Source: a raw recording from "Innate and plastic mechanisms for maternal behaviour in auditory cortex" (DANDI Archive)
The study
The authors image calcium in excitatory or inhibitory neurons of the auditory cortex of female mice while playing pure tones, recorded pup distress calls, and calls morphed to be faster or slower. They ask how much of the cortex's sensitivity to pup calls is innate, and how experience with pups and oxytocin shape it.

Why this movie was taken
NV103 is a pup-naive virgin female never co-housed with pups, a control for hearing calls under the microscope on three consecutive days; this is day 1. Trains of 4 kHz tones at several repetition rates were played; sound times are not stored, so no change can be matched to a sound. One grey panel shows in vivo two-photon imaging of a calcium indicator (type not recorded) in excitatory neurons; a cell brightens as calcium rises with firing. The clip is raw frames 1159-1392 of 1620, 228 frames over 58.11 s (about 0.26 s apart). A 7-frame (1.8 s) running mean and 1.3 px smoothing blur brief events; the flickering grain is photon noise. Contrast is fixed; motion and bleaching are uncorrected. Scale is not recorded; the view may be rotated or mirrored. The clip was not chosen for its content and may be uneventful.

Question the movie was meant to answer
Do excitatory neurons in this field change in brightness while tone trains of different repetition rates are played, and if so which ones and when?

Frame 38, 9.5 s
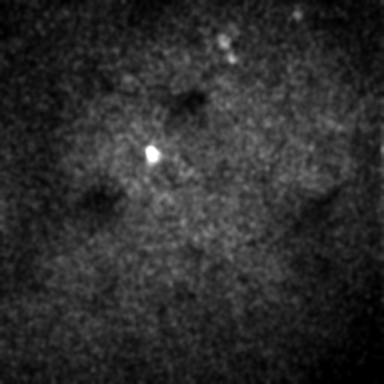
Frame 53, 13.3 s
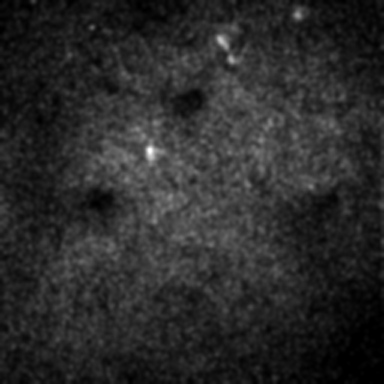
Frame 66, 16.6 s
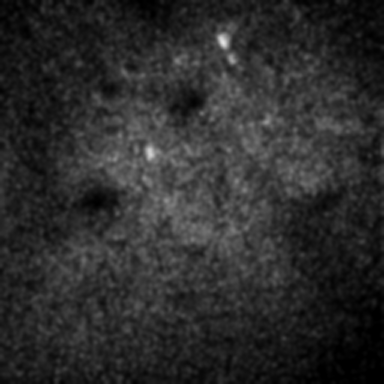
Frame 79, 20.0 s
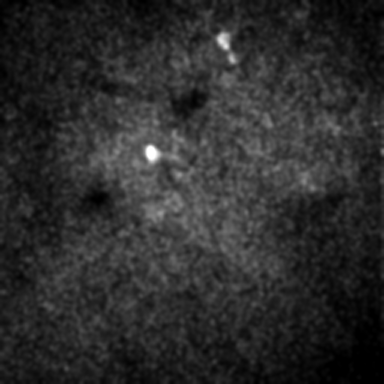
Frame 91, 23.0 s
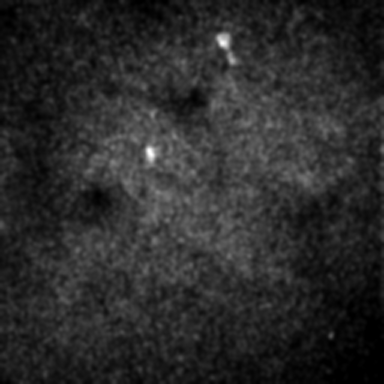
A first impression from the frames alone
Compact soma brightens in a slow, nearly regular series about 10 to 12 s apart. Seen: gains near 10, 21, 31 (weak), 41.5 and 53 s with dim phases between. The body stays in place apart from the one tissue shift. Known: calcium rises with firing, and vasomotion runs near 0.1 Hz in mouse cortex. Inference: recurring tone trains, an intrinsic burst cycle, or a slow arousal or vascular cycle could set the pace. In another recording of this field with morphed calls, the same body stayed nearly constant. That makes a stimulus-specific or state-specific cause worth testing. Five episodes, one of them weak, do not prove periodicity.

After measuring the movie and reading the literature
Auditory cortex cell probably brightens with each sound trial
A mouse auditory-cortex cell that brightened five times, about every ten seconds, was probably answering the tone trains, because its timing fits a 10.24-second trial grid that shows clearly in another mouse's recording.

One cell body in the auditory cortex of a pup-naive mouse brightens five times in 58 s, four strongly and one weakly. What paced it cannot be proved: sound times are not stored, there is no silent recording, and the rest of the 1620 frames was not supplied.

The observation stands. After motion correction and surround subtraction, peaks lie at 10.5, 20.5, 31.2, 41.2 and 53.5 s, 1.7 to 3 times the dim level. Tissue movement falls between events and the surround hardly changes. The 1.8 s running mean blurs edges but cannot create a 10 s series; clipping only lowers the peaks.

The reader left sound, intrinsic bursting and a vascular or arousal cycle open. Lengths of 1620, 2020 and 420 frames equal 20 plus a multiple of 40, suggesting trials of 40 frames, 10.24 s. All five half-rises fall within 4.4 frames of a multiple of 40; the locking has p=0.009 at that phase and 0.04 if the phase is left free. This clip suggested the grid, so the independent test is another mouse hearing frequency sweeps: its field mean rises at five of five grid times, and a blind scan picks 40 frames and the same phase. In the present clip 5 of 25 automatic sources follow the grid and none follow the opposite phase.

Several results go the other way. The body's best period is 41 frames, not 40. In the sweep movie individual sources do not lock, only the field mean. Of the five other movies the grid is clear in one, suggestive in two and absent in two. Most sources in the present clip, 20 of 25, are not locked.

In the morphed-call movie of the same field the body stays off the grid (p=0.58), while another cell rises at five of five grid times (p=0.021), one of two locked among seven hand-placed sources. That is compatible with different cells preferring different sounds; it is not a test of it, and it does not overturn the depositors' note of no pup-call responsive neurons there.

Vascular shading is unlikely: vessel shadows follow neither body nor grid. An intrinsic rhythm remains possible at about 13%. Hearing cannot be told from a startle or arousal reaction to each sound.

The nearest opened paper, PMC11538960, already describes calcium responses to repeated sounds in mouse auditory cortex. Nothing new in kind is left. The source paper could not be opened. The by-product is a hypothesis: the missing sound schedule may sit at every 40th frame in some of these recordings.

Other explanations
1. The cell's own roughly 0.1 Hz burst rhythm: 13%. For: 41 frames fits better than 40; intervals are only near-regular. Against: phase matches another mouse's grid (random-phase chance 0.0025), and other sources in the field share it. Not excluded. 
2. Arousal, startle or movement caused by each sound, rather than auditory drive: counted inside the 80%, cannot be separated; no behaviour recorded. Tissue shifts do not follow the grid here (p=0.55). 
3. Arousal cycle unrelated to sound: 4%. Would share timing across the field, but the match to the grid would be chance. 
4. Vasomotion or blood-volume shading: 1%. Vessel-shadow brightness is uncorrelated with the body (r=-0.10, -0.05) and not on the grid (p=0.89, 0.27). 
5. Motion, focus, instrument or processing artefact: 2%. A 40-frame acquisition artefact should affect all sources, but 20 of 25 automatic sources are not locked and one visible source is not.

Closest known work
Nearest: PMC11538960 (opened by keyword). Two-photon calcium imaging of mouse auditory cortex L2/3, tones and syllables repeated 10 times at 5 s intervals; same = cells judged by averaged response to repeated sounds; differs = young mice P12-21, no trains of varied rate. What is left as new: nothing in kind, only this example and a guess at the missing schedule. 
PMC12685297 (opened by keyword): repeats of the same sound activate different ensembles; same = variable response by trial; differs = holographic study. 
PMC2214813 (opened by keyword): awake rat, sparse and heterogeneous tone responses; differs = electrophysiology. 
PMC11023696 (opened by keyword): spontaneous vasomotion near 0.1 Hz; differs = vessels. 
PMC8387235 (opened by keyword): auditory-cortex photometry of pup-call responses; differs = no single cells.

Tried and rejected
Periodogram of the 25 automatic sources: population best at 21 frames, not 40, in the main clip. 
Fold of the automatic-source average in rec_15981036 at phase 0: not locked, p=0.92. 
Field-mean period scan: 41 frames in the main clip and rec_15980652 but at other phases (9, 24), 43 in rec_15980721, 54 in rec_15980608, 53 in rec_15981167; only rec_15981036 gives 40, phase 0. Phases of different periods are not directly comparable at these frame numbers. 
Field-mean fold at phase 0: rec_15980652 p=0.30, rec_15980721 p=0.06 with one of six trials negative, main p=0.008. 
rec_15980652: hand-placed sources locked 2 of 7 (new p=0.021, c298 p=0.002), not locked 5 of 7 including body and top; automatic sources 4 of 25 at phase 0 and 2 of 25 at phase 20. 
Boxcar deconvolution: noisy, illustration only. 
Assigning the weak event to one train rate: trial order unknown.

